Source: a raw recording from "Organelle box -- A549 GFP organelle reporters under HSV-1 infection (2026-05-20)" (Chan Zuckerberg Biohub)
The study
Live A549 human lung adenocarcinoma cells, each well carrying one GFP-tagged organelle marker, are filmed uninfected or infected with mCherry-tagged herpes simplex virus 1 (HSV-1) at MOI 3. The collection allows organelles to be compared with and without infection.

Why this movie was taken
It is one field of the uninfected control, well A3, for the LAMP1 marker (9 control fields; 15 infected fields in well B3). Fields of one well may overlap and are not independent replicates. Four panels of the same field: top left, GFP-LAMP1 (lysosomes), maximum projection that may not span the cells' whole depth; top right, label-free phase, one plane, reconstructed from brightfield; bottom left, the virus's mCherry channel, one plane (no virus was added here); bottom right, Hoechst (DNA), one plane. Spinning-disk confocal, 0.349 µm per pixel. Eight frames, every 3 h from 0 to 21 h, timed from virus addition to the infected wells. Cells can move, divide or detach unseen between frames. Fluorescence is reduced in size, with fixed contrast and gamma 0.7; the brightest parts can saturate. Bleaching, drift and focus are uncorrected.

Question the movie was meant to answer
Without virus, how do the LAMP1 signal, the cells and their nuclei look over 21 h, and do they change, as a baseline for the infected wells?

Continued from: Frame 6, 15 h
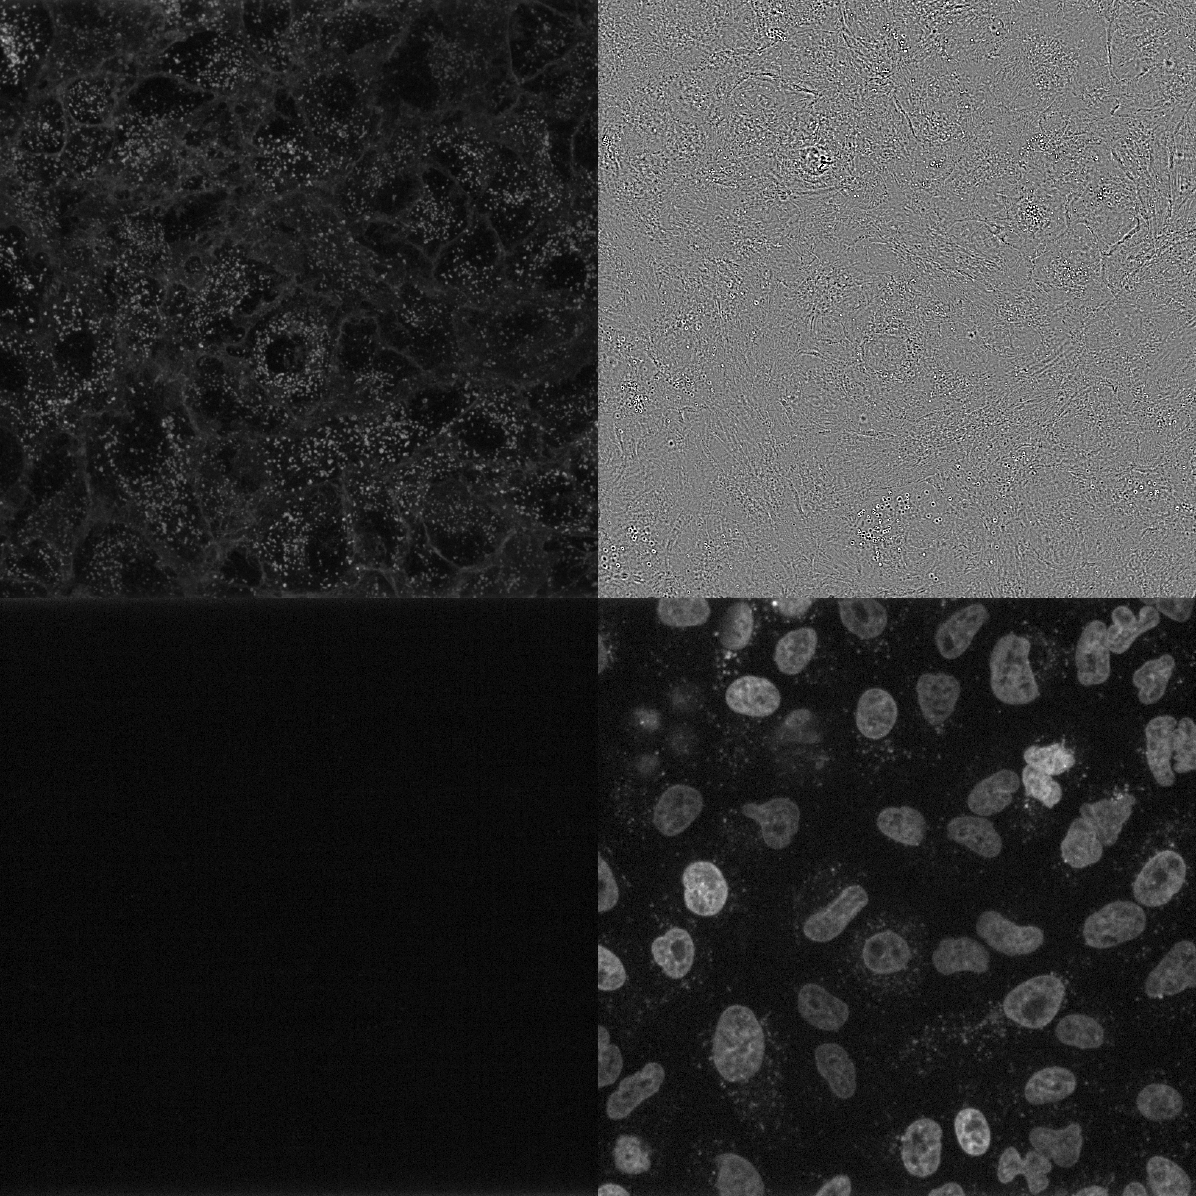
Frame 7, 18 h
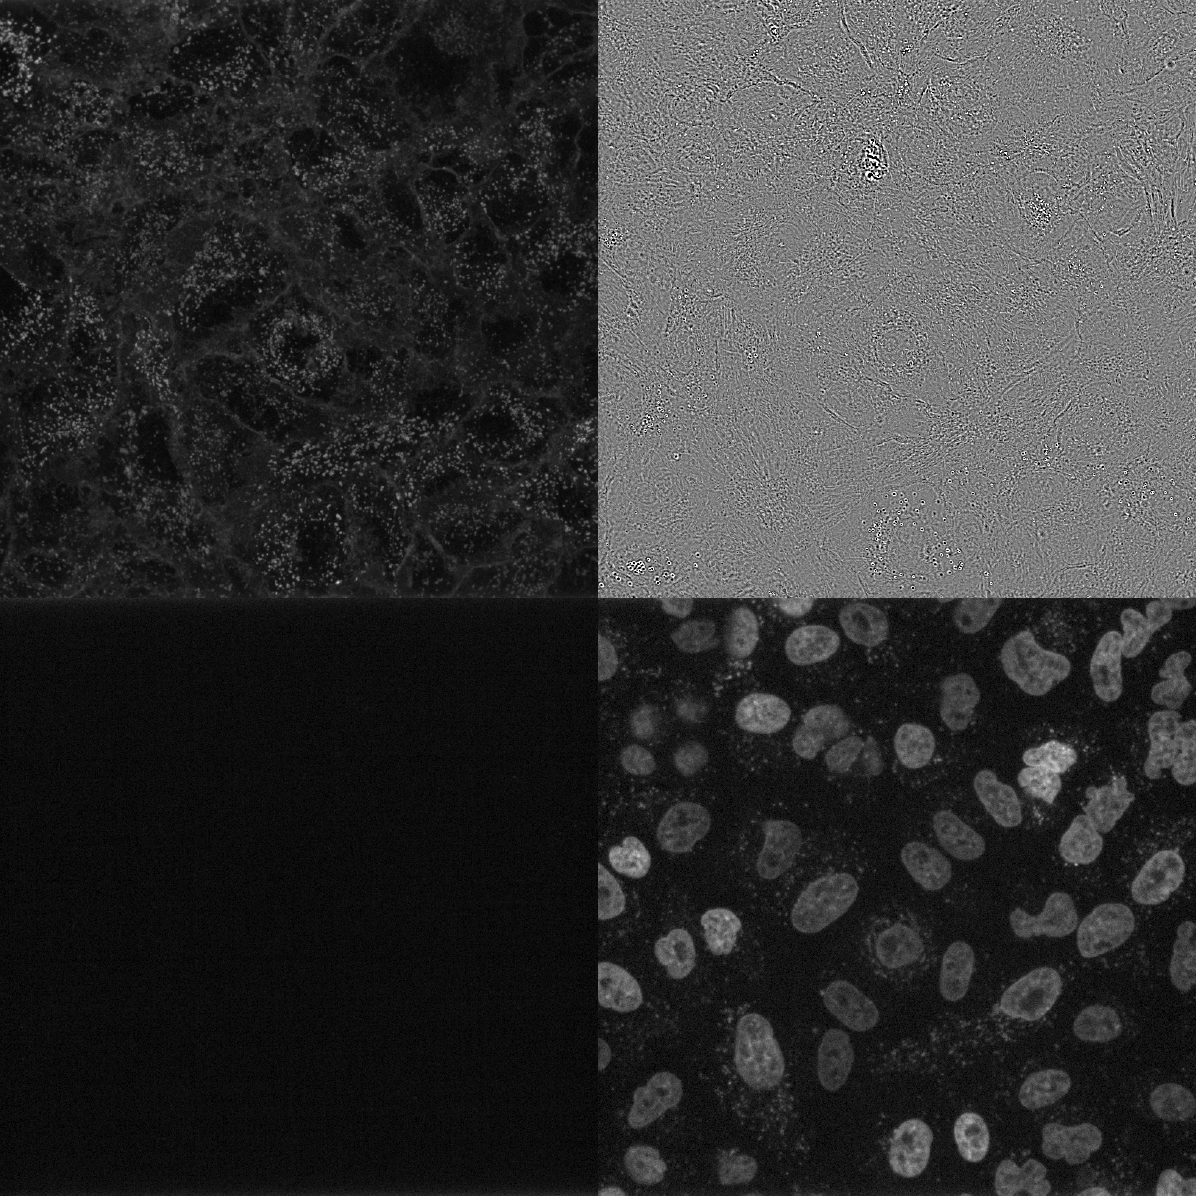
By 18 h the uninfected sheet is confluent and still turning over cells, with no clear mitotic figure in view. One bright, rounded nucleus has been replaced by two smaller bright nuclei on either side of its old position, probably daughters of another unseen division.

The four faint DNA masses from the paired small cells persist, and the two lower ones are now sharp, smooth, rounded nuclei. That weakens my fragmentation alternative and favours crowded post-mitotic cells, though a focus shift could contribute. Another blurred group resolves into overlapping nuclei beneath a refractile body seen in phase. That body has lain over or against nuclei here since 0 h, so it is riding with these cells. It carried LAMP1 signal early on but no longer stands out from its surroundings, fitting a cell remnant lying on or inside them; it may also distort the nuclei imaged beneath it.

The bright, lobed pair remains in contact and misshapen, with a clear LAMP1 border between the nuclei, so two separate daughter cells are likely and a segregation error remains possible. Hoechst specks cluster on their outer sides. Several interphase nuclei broaden, turn or indent as cells rearrange. Lysosomes remain dispersed puncta, the perinuclear ring persists, and mCherry stays dark: irregular nuclei occur without virus.

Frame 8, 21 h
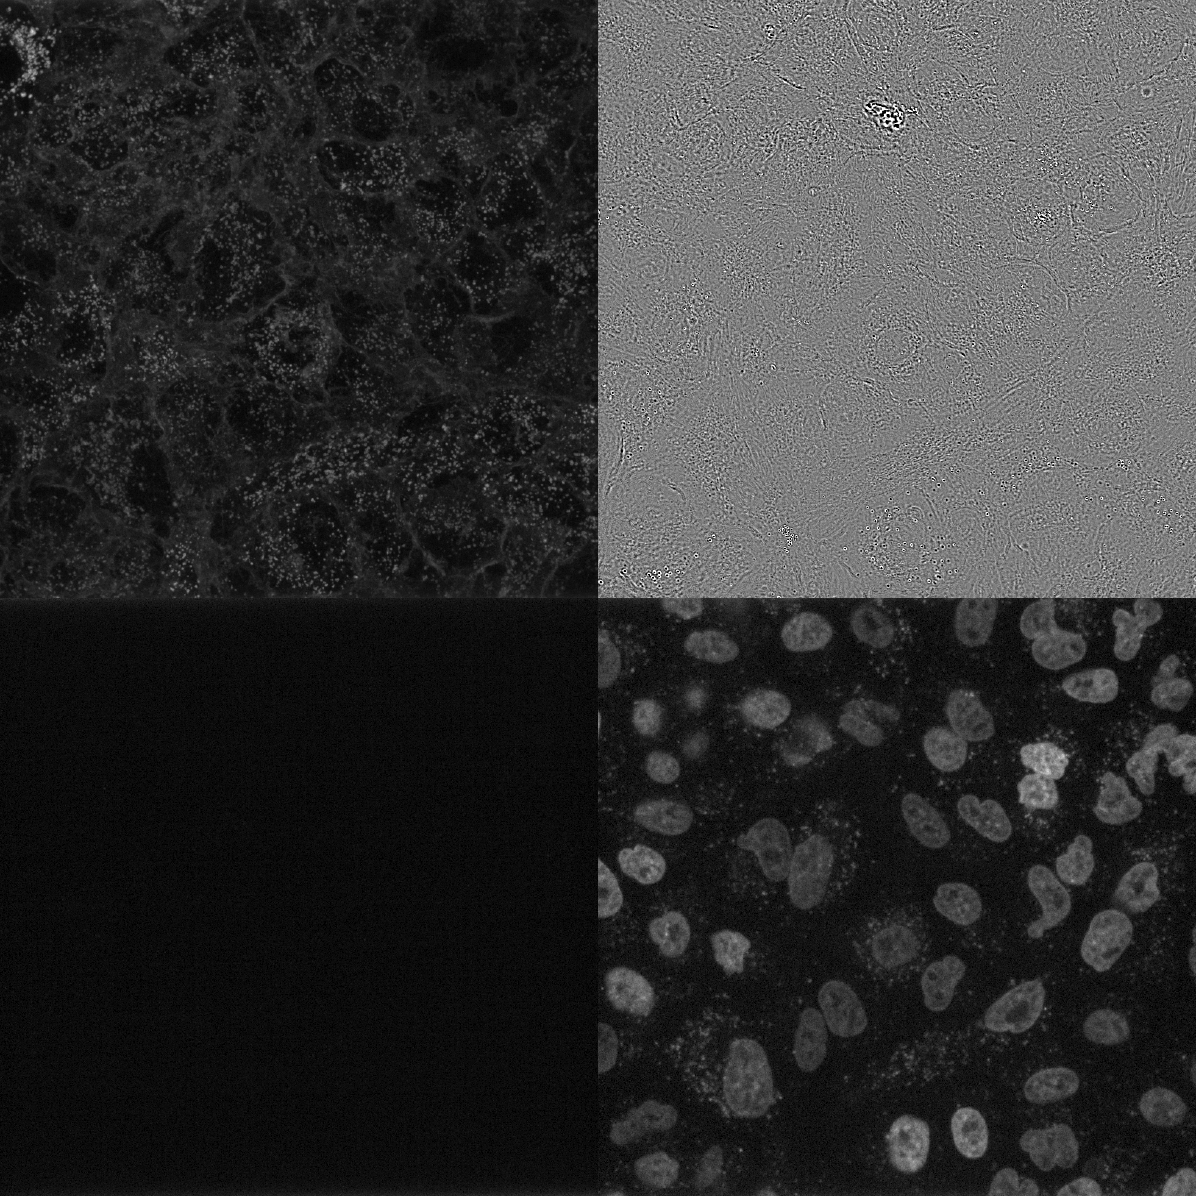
By 21 h the uninfected sheet stays confluent and cells mainly shuffle their positions, with no mitotic figure in view. Neighbouring interphase nuclei slide into contact or apart, and several rotate, notch or bend, probably as motility and crowding push on them.

The bright, lobed pair has drawn out into two rounder, similar-sized nuclei still touching at a narrow contact. That weakens my segregation-error reading: slow re-expansion fits again. A LAMP1 border still separates them and Hoechst specks lie mainly on their outer sides, so they are probably two abutting daughter cells, not one binucleate cell.

Of the four faint nuclei, two remain distinct and two stay blurred, so part of this small cluster probably lies outside the Hoechst plane. The refractile body has moved on with the nuclei it overlies and shows no condensed DNA, making debris or a cell remnant plausible.

Lysosomes remain separate puncta, and the perinuclear ring persists at the same distance from its nucleus, though some signal now overlies the nucleus. A cell cut by the field edge still holds exceptionally large, bright LAMP1 structures. Elsewhere the brightest puncta have dimmed, while average LAMP1 over the cells is nearly steady. With mCherry dark throughout, the baseline is division, sheet closure and irregular nuclei, without general LAMP1 collapse or widespread cell loss.

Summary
These uninfected A549 cells keep a dispersed lysosome population while they divide and spread into a confluent sheet. GFP-LAMP1 marks separate puncta, denser near many nuclei, with weaker signal at cell borders. In other cells, motors on microtubules position such organelles, but 3 h steps cannot show that transport.

At 0 h an open gap splits the sheet. One neighbour is in late anaphase or telophase at 3 h. The oversized-nucleus cell reaches a metaphase-like plate at 6 h, held by retraction fibres, with bright clumped lysosomes. By 9 h two large nuclei, probably its daughters, lie there, and division plus spreading have cut bare substrate from about 17% of the field to under 1%. New gaps open beside rounded dividing cells at 12 h and seal by 15 h, when two abutting small cells have probably become four. The sheet is confluent at 18 and 21 h, without clear mitotic figures. By eye, in-plane nuclei rise from about 30 to about 60, though focus and migration contribute; that fits a published A549 doubling time of about 24 h (PMC7781920). Several nuclei become notched or bent, probably through crowding.

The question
Largely answered for this well. Without virus, LAMP1 stays punctate from 0 to 21 h and varies between cells. Bright clumps appear in one metaphase-like cell (6 h) and over one chromosome mass at 3 h; a perinuclear ring lasts from 0 to 21 h; and a cell at the field edge holds large, bright LAMP1 structures to the end. Clumped or perinuclear lysosomes in a single cell would therefore not indicate infection. Cells proliferate, close the gap (0 to 9 h) and become crowded (15 to 21 h). Lobed, touching or faint out-of-plane nuclei become common, so these shapes alone would not indicate infection either. mCherry stays dark.

The brightest puncta dim steadily, but mean LAMP1 per cell-covered area falls only about 4%. Loss of GFP by bleaching or dilution is thus unlikely to be the main cause here; defocus, or LAMP1 spread into dimmer puncta and membrane as cells pack, fits better. Three other fields of the same well also lose contrast between bright puncta and background, with mean LAMP1 down about 9 to 20%. They are not independent replicates, and this movie alone shows no virus effect.

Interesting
1. Hoechst-channel specks lie on lysosomes. Outside nuclei they coincide with LAMP1 puncta at every time, and the match disappears when one image is shifted by about 2 µm. Hoechst is a weak base, so acid trapping is plausible, but the free dye is dim (PMC7674423), so lysosomal autofluorescence or digested DNA could contribute. Confidence is high for location, low for cause. Test with unstained cells, then by neutralising lysosomes with bafilomycin.

2. Mitotic clumping may follow how LAMP1-rich the cell already is. The cells that clump at 3 and 6 h already had bright puncta in interphase; the 12 h anaphase cell, with none, was LAMP1-poor beforehand, and so is its daughters' region at 15 h. That weakens rounding alone as the explanation. Confidence is low, from so few cells. Test with z-stacks every few minutes and a chromosome marker, sorting cells by LAMP1 level before mitosis.

3. The ring cell may be out of cycle. It stays nearly in place with no division seen over 21 h while many neighbours divide. At least one neighbour without a ring does not divide either, and one cell cycle is about as long as the movie, so this is weak evidence for arrest. Confidence is moderate for non-division, low for arrest. Test with longer filming, a FUCCI reporter, and EdU or p21 staining.

